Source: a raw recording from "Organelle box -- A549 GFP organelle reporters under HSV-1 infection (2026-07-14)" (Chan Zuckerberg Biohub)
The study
Live A549 human lung adenocarcinoma cells, each well carrying one GFP-tagged organelle marker, are left uninfected or given mCherry-tagged herpes simplex virus 1 (HSV-1) at MOI 3 and imaged on a spinning-disk confocal.

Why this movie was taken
It is one field of many, from infected well D1, in a collection pairing organelle reporters with label-free, viral and nuclear channels; fields from infected well C1 and uninfected wells A1 and B1 share its marker and display settings. It was not chosen for what it shows. Top left: GFP-NCLN, an endoplasmic reticulum marker (maximum projection, which may not span the cells' whole depth). Top right: label-free phase reconstructed from brightfield, one plane. Bottom left: viral mCherry, which fills infected cells, one plane. Bottom right: Hoechst (DNA), one plane. Six frames, at 0, 3, 6, 9, 12 and 15 h after virus was added; 0.351 µm per pixel. Cells can move, divide or detach unseen between frames. Fluorescence is reduced in size, with gamma 0.7 and fixed contrast; the brightest parts can saturate. Bleaching, drift and focus are uncorrected.

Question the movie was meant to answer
Do the ER reporter, cell shape, nuclei and viral mCherry signal change over 15 h after virus is added, and if so when and in which cells?

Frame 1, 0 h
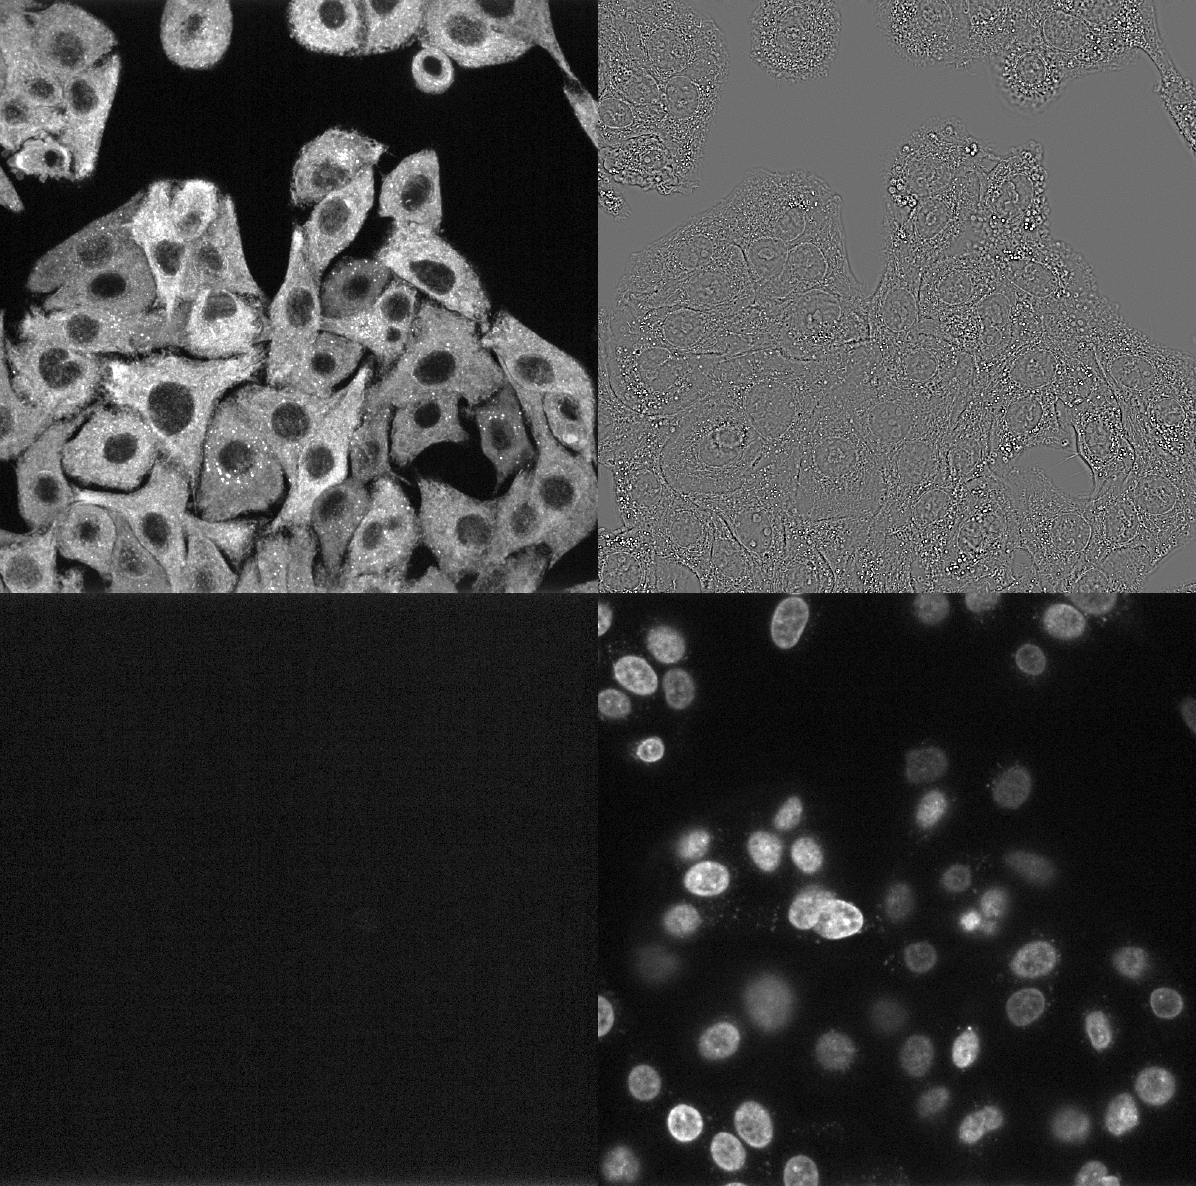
These A549 cells are lung epithelial tumour cells growing as flat, adherent islands with free edges. Their GFP-NCLN labels nicalin, an ER membrane protein that other work places in a translocon-associated complex helping multi-spanning membrane proteins insert (PMC7505659). HSV-1 is known to fuse with the cell, send its capsid along microtubules to a nuclear pore and release its DNA into the nucleus. Genes are then expressed in waves, replication compartments displace host chromatin, and the ER makes the viral glycoproteins, so nucleus and ER are both places to look for a response.

At 0 h the cells look essentially uninfected. The ER fills each cytoplasm out to its edges and leaves the nucleus dark, while its brightness varies between neighbours, probably through unequal reporter expression. Some cells also carry bright NCLN puncta; because they precede any viral expression, they cannot be read as an infection effect. Most nuclei are smooth ovals with textured chromatin, the blurred ones probably lying outside the single focal plane. One mid-island cell has a micronucleus, since its ER leaves a large and a small gap; a separate, very bright DNA body beside them is probably a dying-cell remnant. That spot has a trace of red signal, probably autofluorescence, because bright clumps in an uninfected field glow similarly. No other cell shows mCherry above background, as expected before viral genes have been expressed; it does not show which cells virus has reached.

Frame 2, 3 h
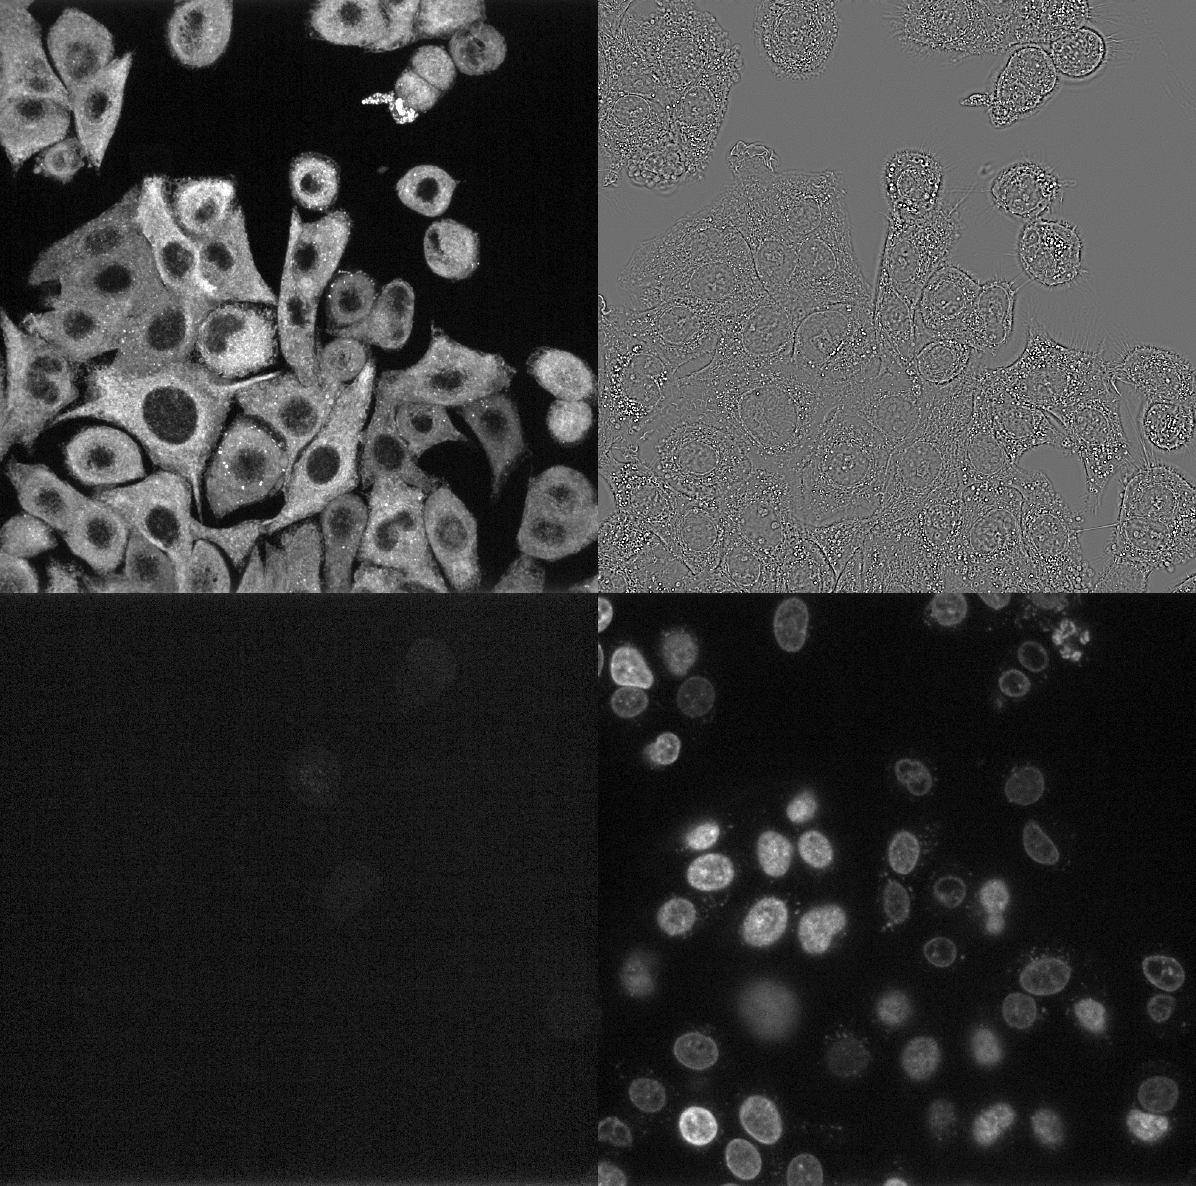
Infection is now becoming detectable in a few cells as the island's free edge comes apart. Cells there have pulled in and rounded up, leaving thin fibres that are probably former attachments, while many interior cells remain spread and joined. HSV-1 is known to disrupt adhesion and the cytoskeleton, so early cytopathic effect is likely, though ordinary motility may contribute.

Very faint mCherry appears in five or six of the rounded cells, suggesting early viral gene expression, but other rounded cells show none. They may be infected below detection. In one upper-edge cell the mCherry forms fine grains inside a nucleus whose chromatin is already broken into patches, resembling the small replication foci that other work sees before they merge (PMC6832731). Several nuclei in rounded cells have a DNA rim around a paler interior. This is probably early chromatin displacement, since such rims are rare in uninfected fields; one rimmed round cell in mid-island still lacks mCherry. Focus can mimic a rim in any single cell.

The ER still fills the cytoplasm, compacted as cells round, and bright puncta persist without a clear increase. One rounded upper-edge cell without visible mCherry contains clumped DNA arranged in a ring, either mitotic or dying. The bright mid-island DNA body has gone, while the cell beside it keeps its nucleus and micronucleus.

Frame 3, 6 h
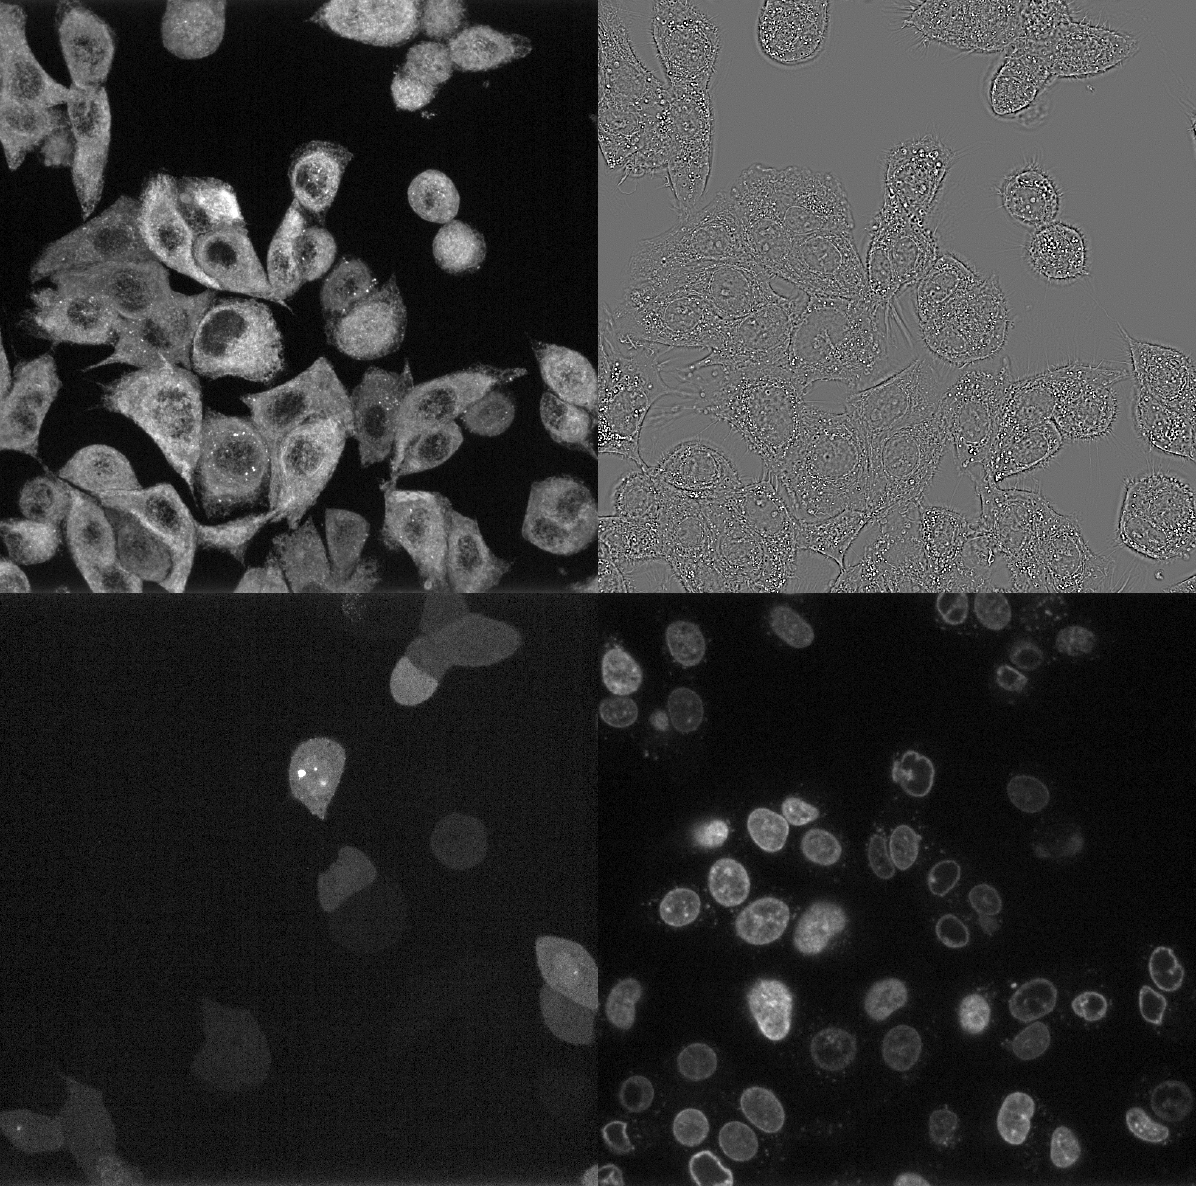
Viral gene expression is now well under way, but out of step between cells: some sixteen to eighteen contain mCherry, from bright to barely detectable, while most of the island's interior remains below detection. Uneven virus dose and differing host-cell states could cause this spread; even at MOI 5, onset is known to vary by more than 3 h between cells (PMC5671993).

The nuclei of the brighter cells strengthen the chromatin-displacement reading. Several, especially at the field's edges, now have sharp, sometimes buckled DNA rims around emptied interiors, whereas many mCherry-negative nuclei keep textured chromatin. The upper-edge cell with the brightest mCherry spots carries them within its hollowed nucleus, probably at sites of viral replication or assembly. The match is imperfect: a small cell in the right of the island has a rim without clear mCherry.

The mid-island round cell that had a rim but no mCherry now shares one outline with its micronucleated neighbour, and faint mCherry fills that outline evenly around both nuclei. Fusion is likely, although overlap is possible.

The island opens gaps as even mCherry-negative cells retract, while some edge cells have lengthened, so shape alone does not identify infection. NCLN still fills the cytoplasm without consistent reorganisation; the puncta in one weakly mCherry-positive island cell were already there. The cell noted for clumped DNA now appears to have an intact nucleus and is mCherry-positive, making death less likely.

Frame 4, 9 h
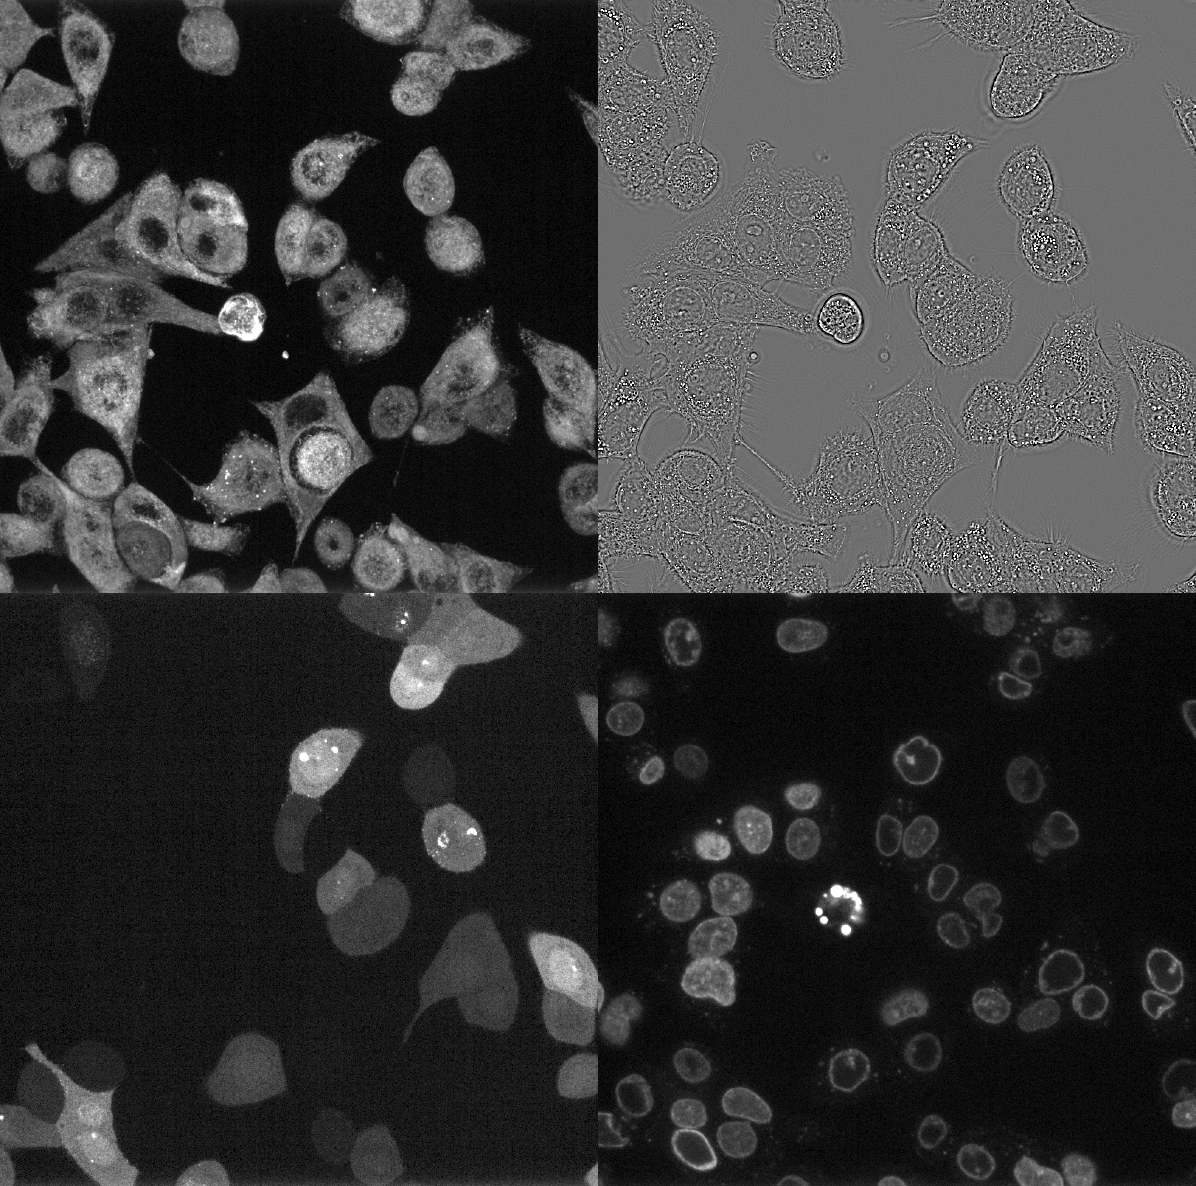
Infection is spreading through the viral expression programme: mCherry is brighter in most cells already positive and newly detectable in others, bringing the total to nearly thirty. Intense spots have formed in more of the bright cells, including the lower of the rounded pair, and several lie within hollowed nuclei, consistent with replication or assembly sites. The upper-edge cell with early spots has also swollen its nucleus, from about 135 µm² at 3 h to 245 µm² in this plane, as expected if viral compartments are expanding.

Chromatin displacement now tracks infection more closely. The punctate island cell gained mCherry as its textured nucleus became a DNA rim, and the small rimmed cell lacking clear mCherry at 6 h is now positive, so nuclear change can probably precede detectable reporter. The mCherry-negative left-central island keeps textured nuclei.

One mid-island cell has died, apparently by apoptosis, with a shrunken body, condensed NCLN and beaded DNA. It has no visible mCherry, so infection is not shown to be the cause. Nearby, a rounded cell sits within or over a spread neighbour; its nucleus is already hollow although its mCherry barely exceeds background. The projection cannot distinguish engulfment from overlap. Elsewhere, NCLN mostly follows cell shape, without consistent ER remodelling.

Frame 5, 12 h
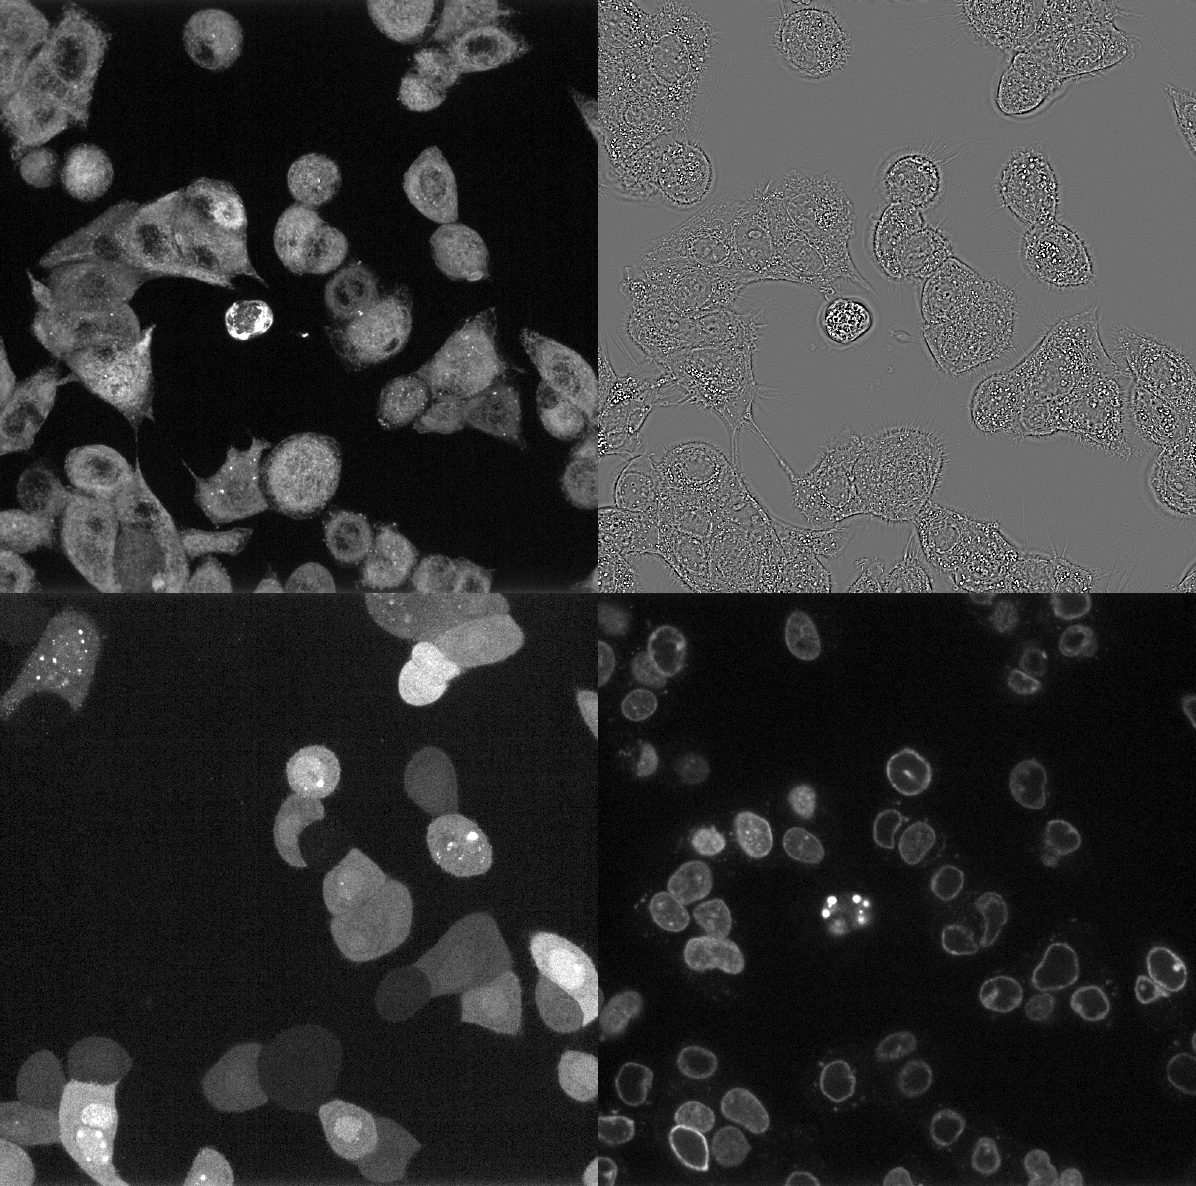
Viral expression continues to ramp up in a staggered way. Most positive cells have brightened, and a cell near the lower edge has gone from faint to strong, nucleus-enriched mCherry within three hours. The upper-left corner cell, previously faint, now carries many mCherry spots as its chromatin clears toward a rim; some spots lie outside the nucleus, so they may include cytoplasmic assembly or trafficking sites. Spots faded in the bright upper-edge pair, through redistribution or focus. Two other cells of the upper-left cluster are becoming faintly positive.

Rounding also progresses: a tapered positive cell has become spherical. The spread cell that overlapped a rounded neighbour has retracted, leaving one round outline with two nuclei. New faint mCherry fills that outline evenly, which favours a shared cytoplasm, and so fusion, though engulfment or overlap remains possible. Elsewhere, a bright crescent-shaped cell meets a barely positive neighbour at a sharp boundary, arguing against cytoplasmic mixing there.

The left-central island remains mCherry-negative with textured nuclei. The apoptotic cell persists, still without mCherry, and NCLN shows no consistent remodelling beyond cell shape.

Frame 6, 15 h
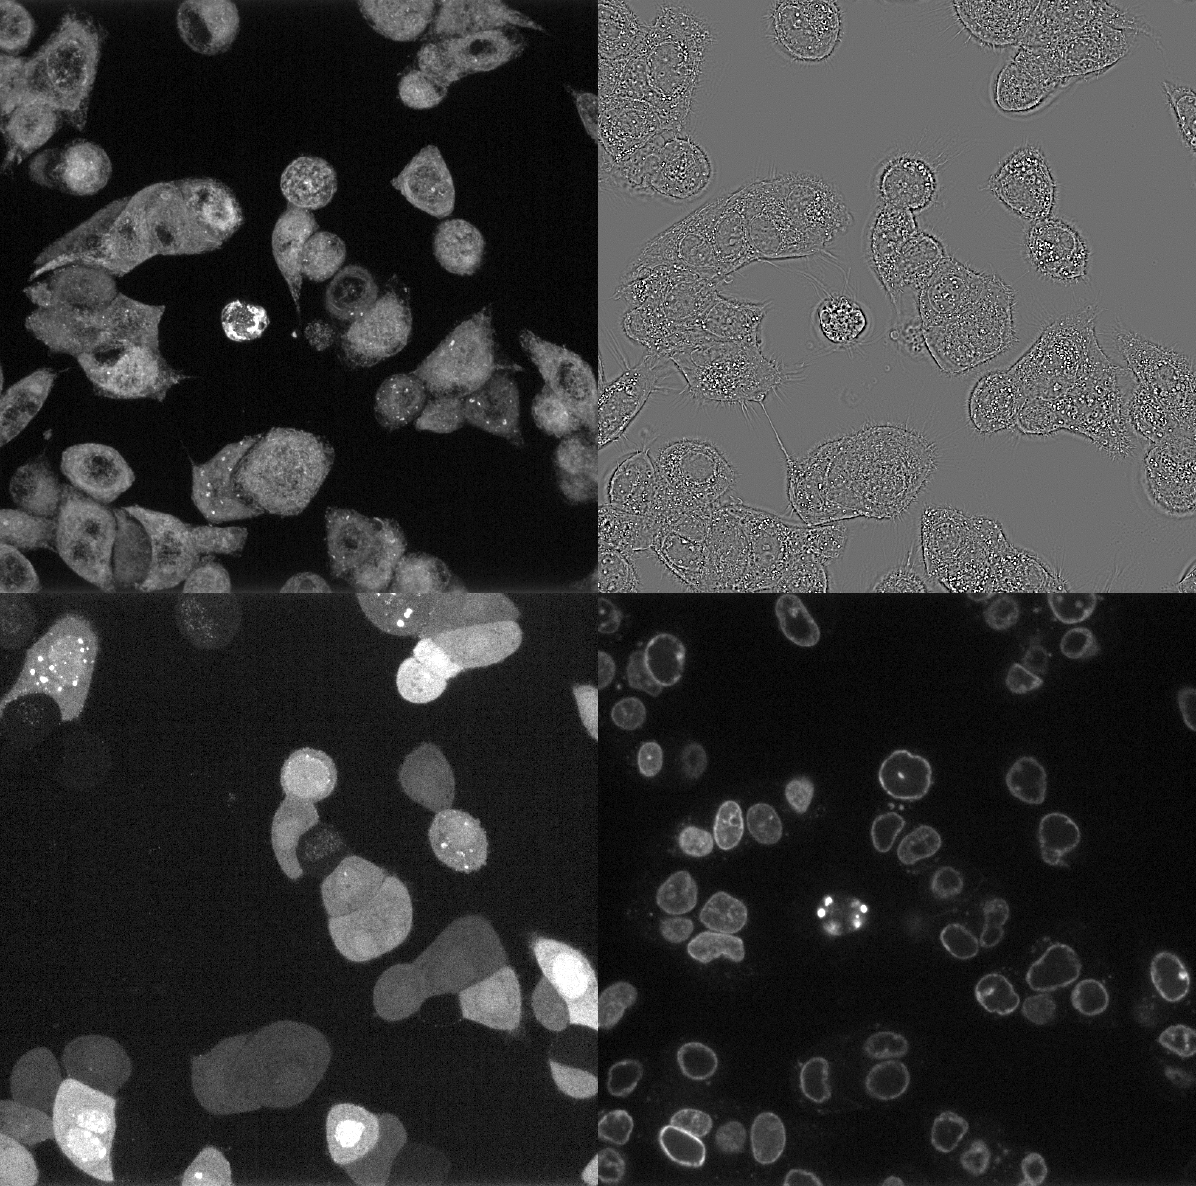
Infection is still recruiting cells at 15 h, while the earliest infected ones intensify. The isolated round upper-edge cell and a round cell below the upper-left cluster are newly mCherry-positive, and two cells in that cluster that were barely positive at 12 h have brightened. In the upper-edge cell and those two, fine mCherry specks lie inside the nucleus, resembling early viral replication foci. They favour cells early in their own infection over newly arrived particles; slow first-round infection and infection by progeny virus remain possible causes of the delay. The crescent cell's weakly positive neighbour has brightened with nuclear specks too, yet remains separate as the crescent cell extends a tail.

In the upper-left corner cell, spots have brightened as chromatin clears into a sharp rim, while the lower-edge cell has concentrated mCherry strongly in its nucleus. The binucleate cell and its spread neighbour now nearly match in mCherry, but a visible NCLN boundary argues against complete fusion.

NCLN looks coarser in one strongly infected round cell, possibly local ER reorganisation or vacuolation, but most infected cells show no shared change. The left-central island remains negative with textured nuclei, so infection is still incomplete.

